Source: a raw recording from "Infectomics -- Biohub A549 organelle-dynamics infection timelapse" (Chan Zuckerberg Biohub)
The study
Live A549 human lung adenocarcinoma cells carrying a fluorescent organelle reporter were filmed in 3D over time on Mantis, a correlative label-free and light-sheet microscope. The archive was made to follow organelles in uninfected, Zika-infected and dengue-infected cells. With this marker, the record lists 12 uninfected fields and 12 dengue fields (MOI 5).

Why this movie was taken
It is one uninfected control field; no virus or vehicle was added. Top panel: fluorescence, green = SEC61B (endoplasmic reticulum). A viral sensor (magenta) is listed, but this well shows only background there, so its cells appear to lack it; no channel reports infection. Bottom panel: label-free phase of the same field, one plane. 0.182 µm per pixel; 50 frames, 26.6 min apart, from 3.5 h to 25.24 h after the plate's other wells were infected (taking the archive's time as the first frame). Fluorescence is a projection that may not span the whole cell depth, reduced in size, with gamma 0.7 and fixed contrast; the brightest parts can saturate. Bleaching, drift and focus are uncorrected. Fields of one well may overlap. The movie was not chosen for what it shows and may be uneventful.

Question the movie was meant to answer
Without virus, how do the endoplasmic reticulum signal and the cells' shape, position and number behave over about 22 h, as a baseline for infected wells?

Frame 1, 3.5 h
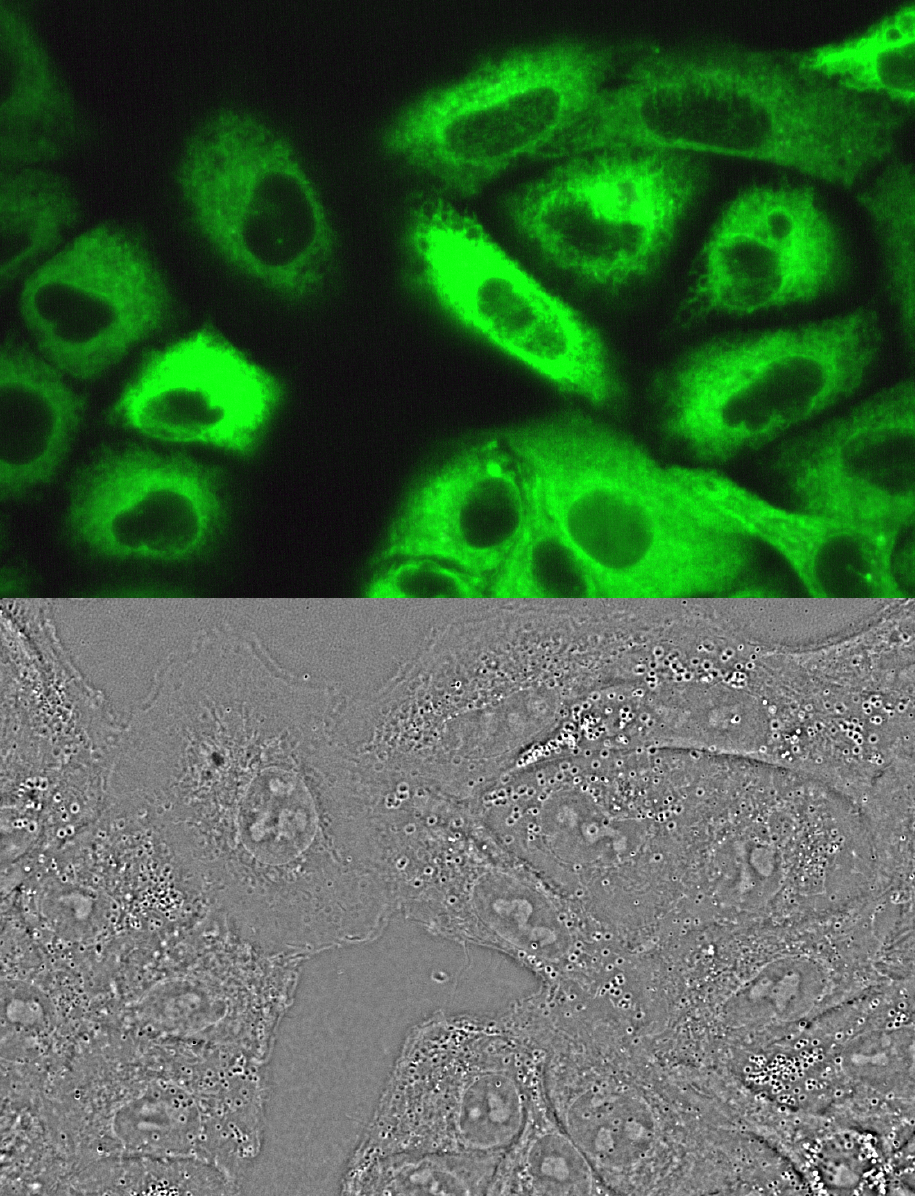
These A549 cells, a lung adenocarcinoma line with alveolar type II-like traits, grow as a flat, motile epithelial sheet. SEC61B, a small tail-anchored subunit of the Sec61 translocon, marks the endoplasmic reticulum, the continuous membrane system where secretory and membrane proteins are made and lipids synthesised; its membrane is continuous with the outer nuclear envelope. Dengue virus replicates on remodelled ER membranes, so these uninfected cells show how much the ER changes through growth, migration and division alone.

The cells now look like healthy, spread interphase cells: nuclei appear as SEC61B-poor ovals, prominent nucleoli show in phase, and no cell is clearly rounded for mitosis or dying. The ER is densest around the nucleus and frays into a reticular edge, while thin lamellae seen in phase reach well beyond the detectable reporter, most clearly in the broad cell beside the gap. Reporter level varies strongly between neighbours, probably from uneven expression and cell thickness; the brightest cells may be saturated, so brightness alone cannot signal ER stress or expansion. Many cells hold refractile granules, perhaps lipid droplets or lamellar body-like organelles. The sheet is not closed: bare substrate remains between cell groups, leaving room to spread or migrate.

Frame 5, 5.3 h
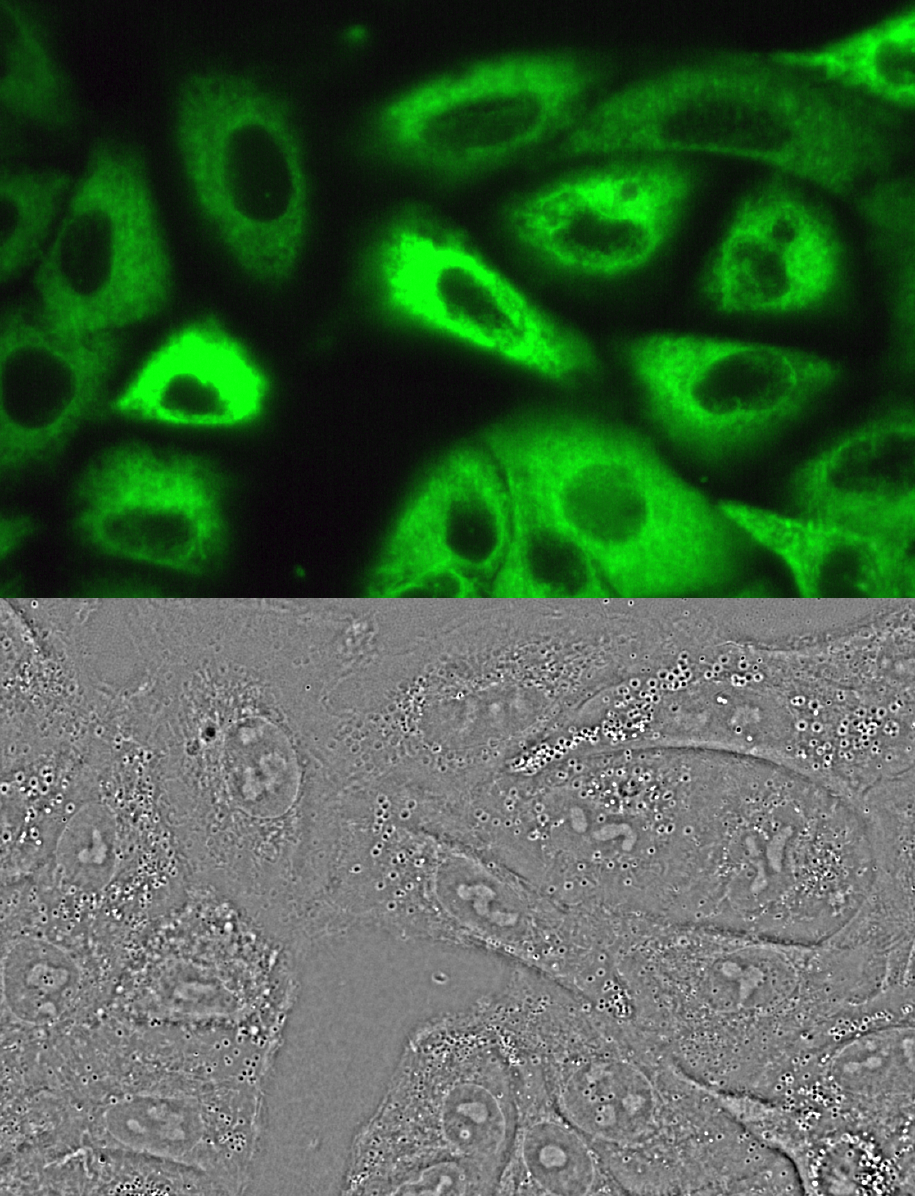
The cells are rearranging within the sheet while staying in interphase, and the ER travels with each cell body; nothing here reports a real change in its amount. Along the left, one cell has moved about a nuclear length and elongated, with its nucleus and surrounding ER shifting together, as expected when the cytoskeleton carries nucleus and ER forward as a unit. The upper-left cell with the broad lamella and its neighbours have spread into much of the bare upper substrate, while the central gap persists.

Elsewhere cells pull in. Between 4.8 and 5.3 h, a long process lying against the large ER-rich cell withdraws to a sharp tip, probably by actomyosin-driven detachment. The brightest left-hand cell becomes compact and granular in phase, suggesting contraction and thickening; its nucleus and nucleoli persist, so it has not visibly entered mitosis.

The frayed ER margins look smoother and the bright spindle-shaped cell dimmer, but defocus or bleaching could explain both. I see no division or death.

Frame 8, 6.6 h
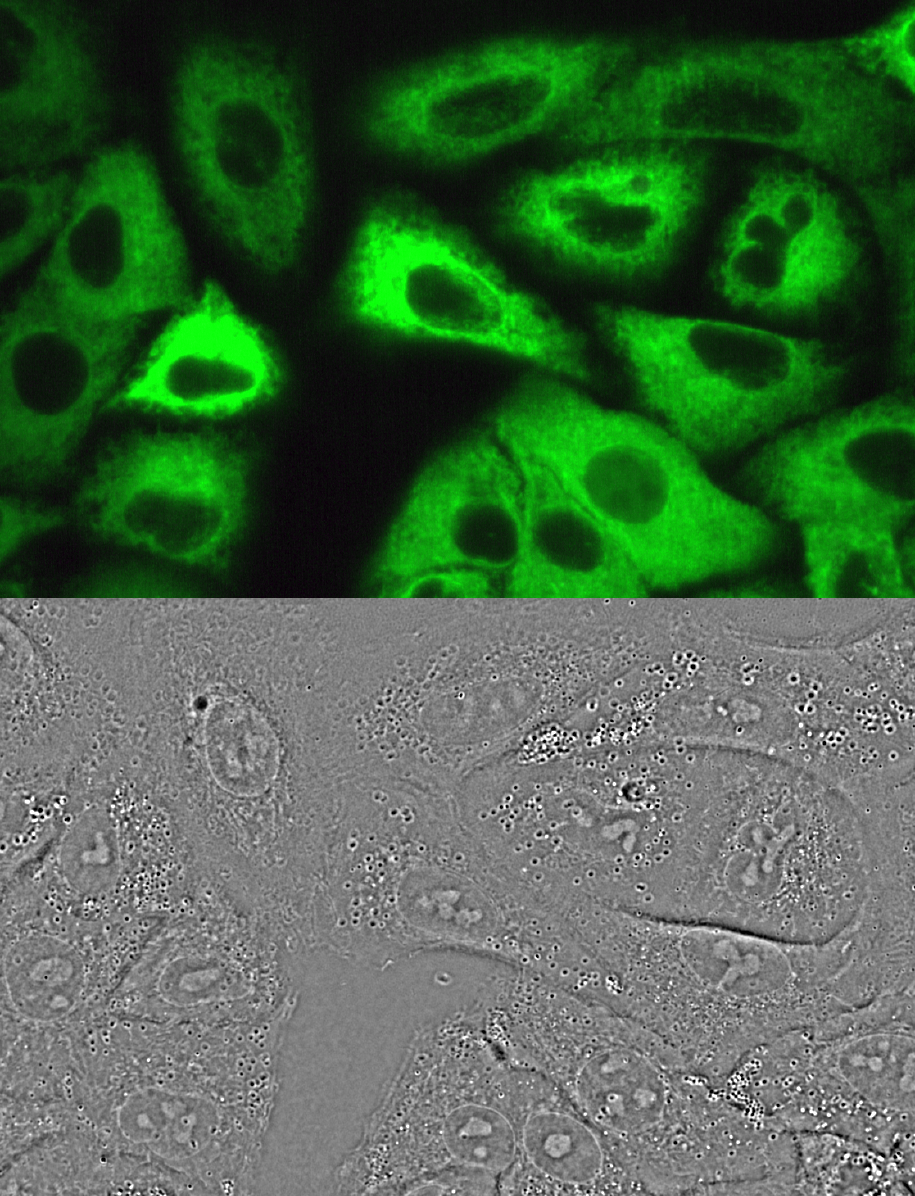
The cells keep trading territory by local retraction and spreading, and the contraction suspected in the brightest left-hand cell has proved reversible. By 6.6 h it has flattened: its coarse phase granularity has faded, its nucleus is distinct again and its ER sends out a new projection, so it was not rounding for mitosis.

The withdrawing process at lower right is gone by 5.7 h, and the large ER-rich cell then extends toward that space, suggesting that space freed by a neighbour is quickly used. The spindle-shaped cell broadens and advances its ER-rich end, probably its leading side. The triangular cell's nucleus shifts against its border with the cells above, perhaps moved by cytoskeletal forces. In the bean-nucleated cell right of centre, a dark, round inclusion about 2.7 µm across takes shape in phase next to the nucleus, where the ER already has a small hole.

ER now outlines lobed, dark compartments in the upper-right cell, probably a multilobed nucleus. Since nuclei and frayed ER margins sharpened across the field, a focus change may have revealed this shape. I see no division or death.

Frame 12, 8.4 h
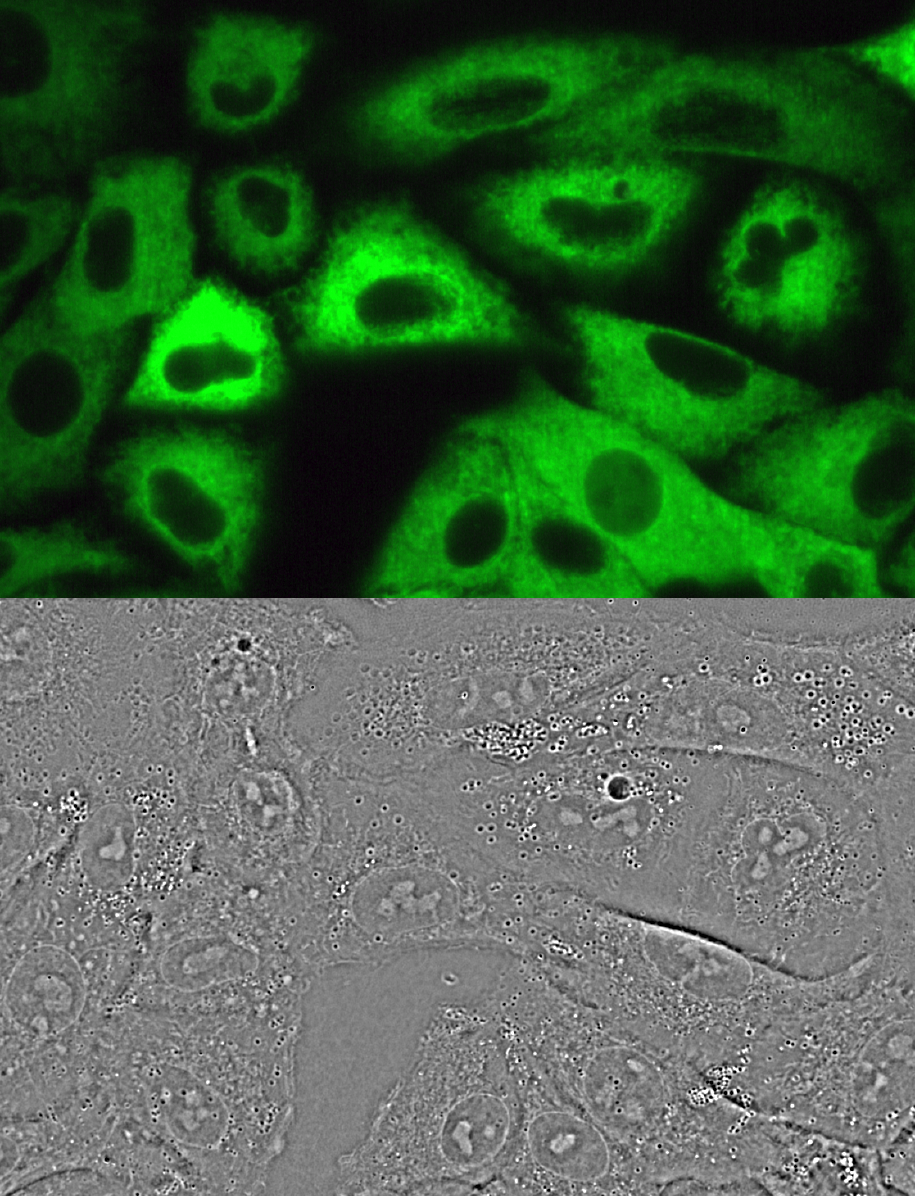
The elongated upper-left cell completes the first division in this field, raising the cell count by one without any virus. Spread at 6.6 h, it shortens and loses its distinct nuclear boundary by 7.0 h, with radial retraction fibres still tethering it to the substrate. By 7.5 h it is rounded, and its ER encircles a reporter-poor centre, consistent with metaphase chromosomes and spindle excluding membrane. By 7.9 h two daughters are joined by a thin, refractile bridge, probably the midbody. At 8.4 h the bridge persists, so abscission is not evident, but both daughters have flattened, with ER-bounded nuclei and nucleoli visible in phase. Mitotic ER is thus redistributed and partitioned between the daughters, a rapid remodelling that infected wells must be compared against.

The spindle-shaped cell advances from its ER-rich end, sends ER-containing protrusions toward the brightest cell, then withdraws its opposite tail, supporting the earlier guess about its leading side.

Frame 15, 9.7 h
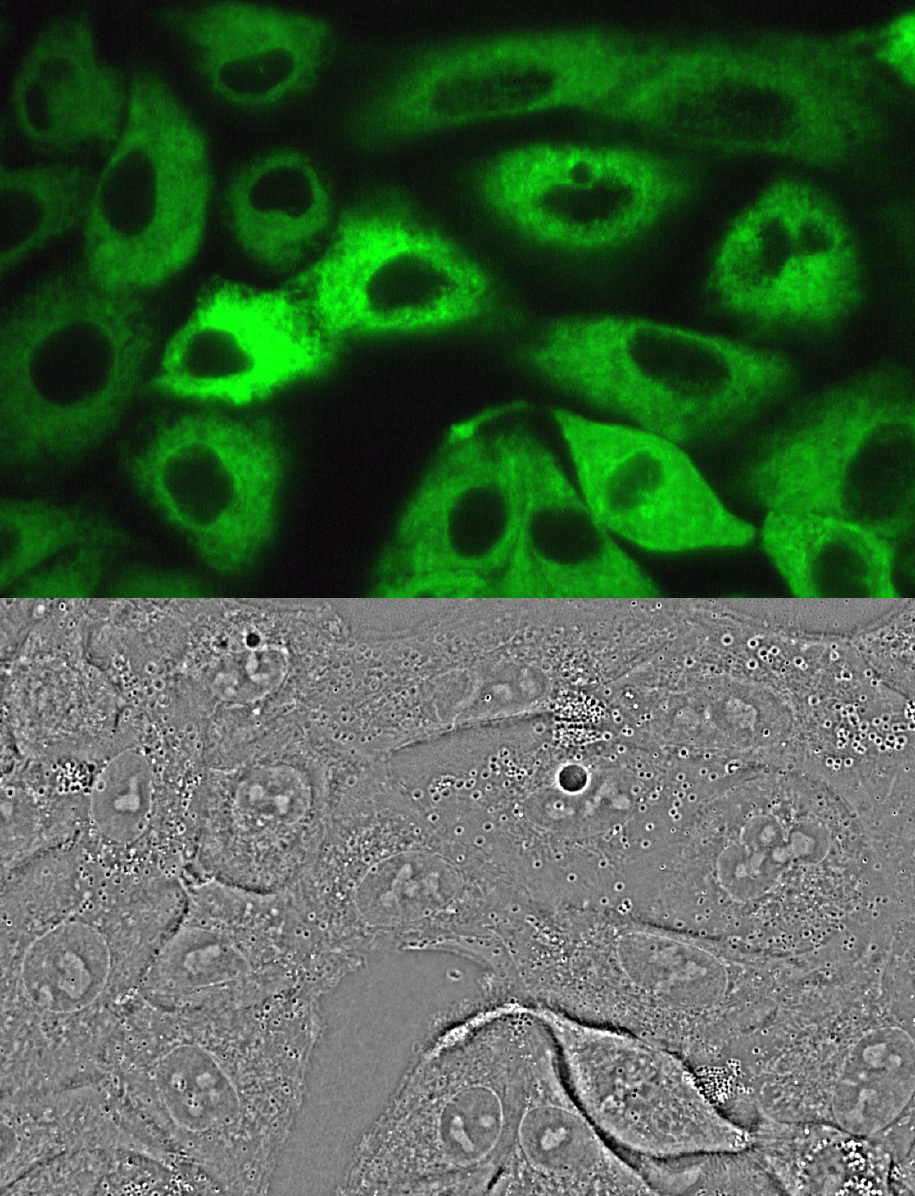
The large ER-rich cell at lower right contracts abruptly, probably as mitotic rounding begins. It is still spread at 9.3 h, with a round, clearly bounded nucleus. By 9.7 h it is a thick lens with strongly refractile edges, and an ER-containing strand left behind arches over its neighbours. Its nuclear boundary is lost in phase and its ER-poor centre is smaller and hazier, much as the upper-left cell looked before dividing. The brightest cell's contraction proved reversible, however, so mitosis is not yet certain.

In the upper-left corner another cell very probably divides. Flat with an oval nucleus at 8.8 h, it is a refractile sphere with retraction fibres at 9.3 h, its ER ringing a ragged reporter-poor centre. By 9.7 h it is flatter and granular, with only a small ER-poor crescent, as in a fresh daughter; a sister would lie out of view.

The two daughters of the first division have probably completed abscission: their bridge persists at 8.8 h, has shrunk to a short refractile remnant by 9.3 h, and they have moved apart. The brightest cell repolarises, with its ER mass swinging from above the nucleus to the side facing its central neighbour. Their ER margins now meet, without evidence of fusion.

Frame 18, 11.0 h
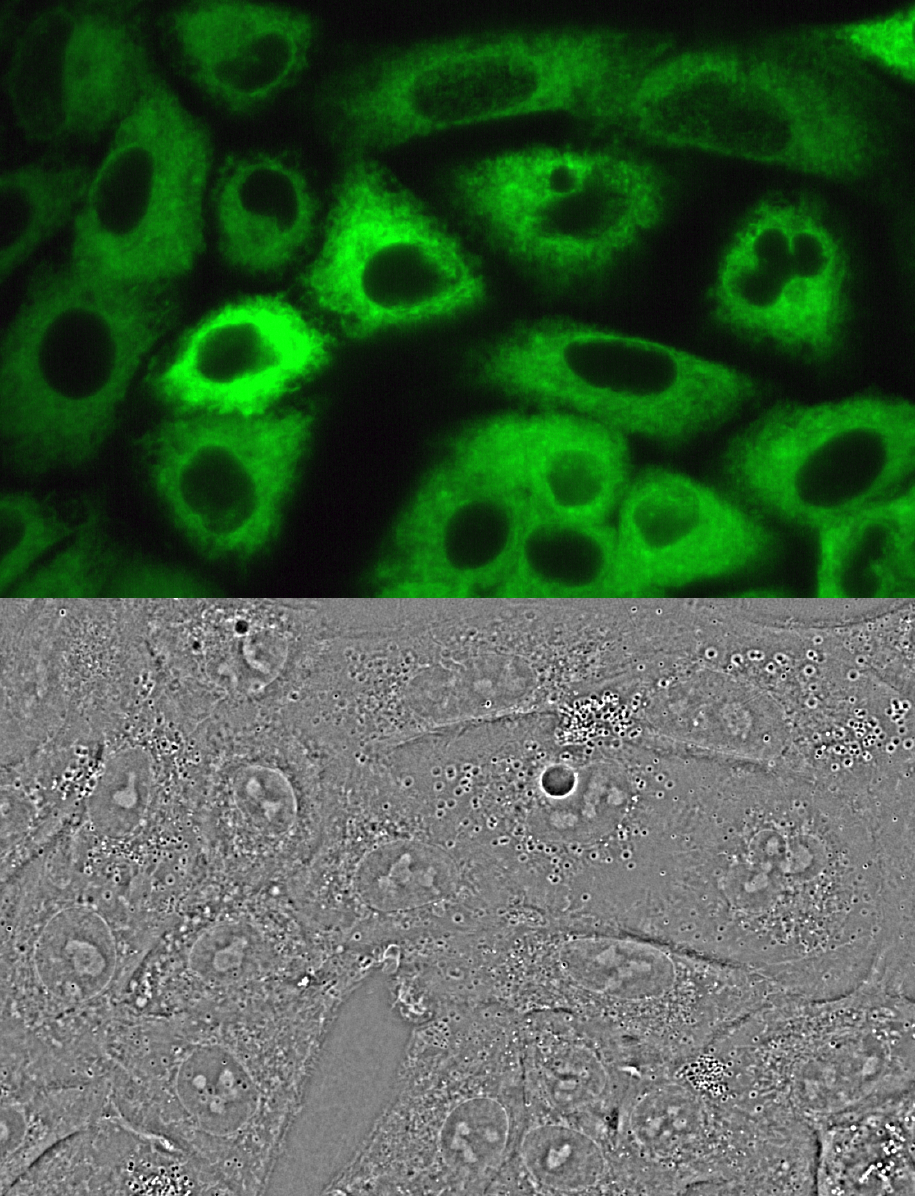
The large ER-rich cell has divided, confirming the mitosis suspected at 9.7 h and giving the second division with both daughters in view. Metaphase fell between frames: by 10.2 h two compact, refractile daughters sit side by side. By 10.6 h both are flattening, and small ER-poor crescents mark their nuclei. By 11.0 h these have become larger, rounder, ER-bounded nuclei with nucleoli visible in phase, as expected when ER membrane rebuilds the envelope around chromatin and import swells the nucleus. The left daughter spreads back along the strand left over its neighbours, suggesting that retained adhesions guided respreading; in other cultured cells, daughters respread along retraction fibres into the mother's footprint [PMC7614879].

The upper-left corner cell follows the same course: its small ER-poor crescent widens into a large, lobed, ER-bounded nucleus by 10.2 h, supporting a division there.

The brightest cell pulls away from its central neighbour, compacts with a granular border by 10.2 h, then redistributes its ER around the nucleus. Their clean separation supports contact without fusion. Spreading neighbours narrow the central gap. The upper-right cell's lobed nucleus persists without division, so odd nuclear shape belongs in the uninfected baseline.

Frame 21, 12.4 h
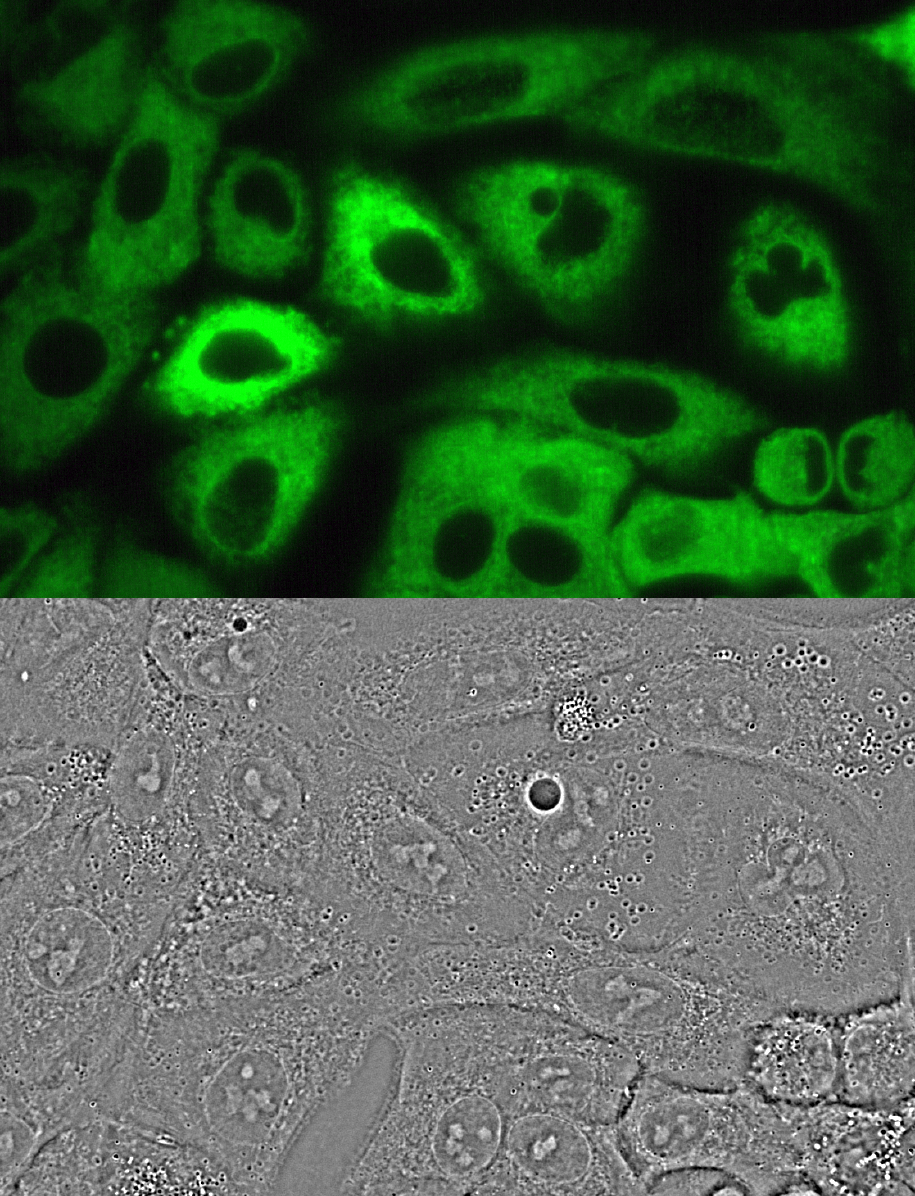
The cell at the lower right edge completes the third division seen here with both daughters in view, this time with metaphase caught directly. It is flat with an intact oval nucleus at 11.0 h. By 11.5 h it has pulled in and its ER-poor centre is small and ragged, suggesting the nuclear envelope has broken down. At 11.9 h it is a sphere whose ER surrounds a narrow reporter-poor bar, most likely the metaphase plate and spindle. By 12.4 h two round daughters have separated across that plane. Each holds ER beside a reporter-poor zone, either re-forming nucleus or leftover spindle region.

The neighbouring daughter from the second division extends into the vacated space and meets the edge cell. Spreading cells also close the upper end of the central gap.

In the cell right of centre, the round inclusion has grown steadily, from about 2.7 µm across at 6.6 h to about 5.2 µm, roughly seven times the volume. It excludes SEC61B, has an ER rim and sits in a notch of the nucleus. Such growth and its dark interior in phase suit a swelling or fusing vacuole, though a large lipid droplet is not excluded. It belongs in the uninfected baseline.

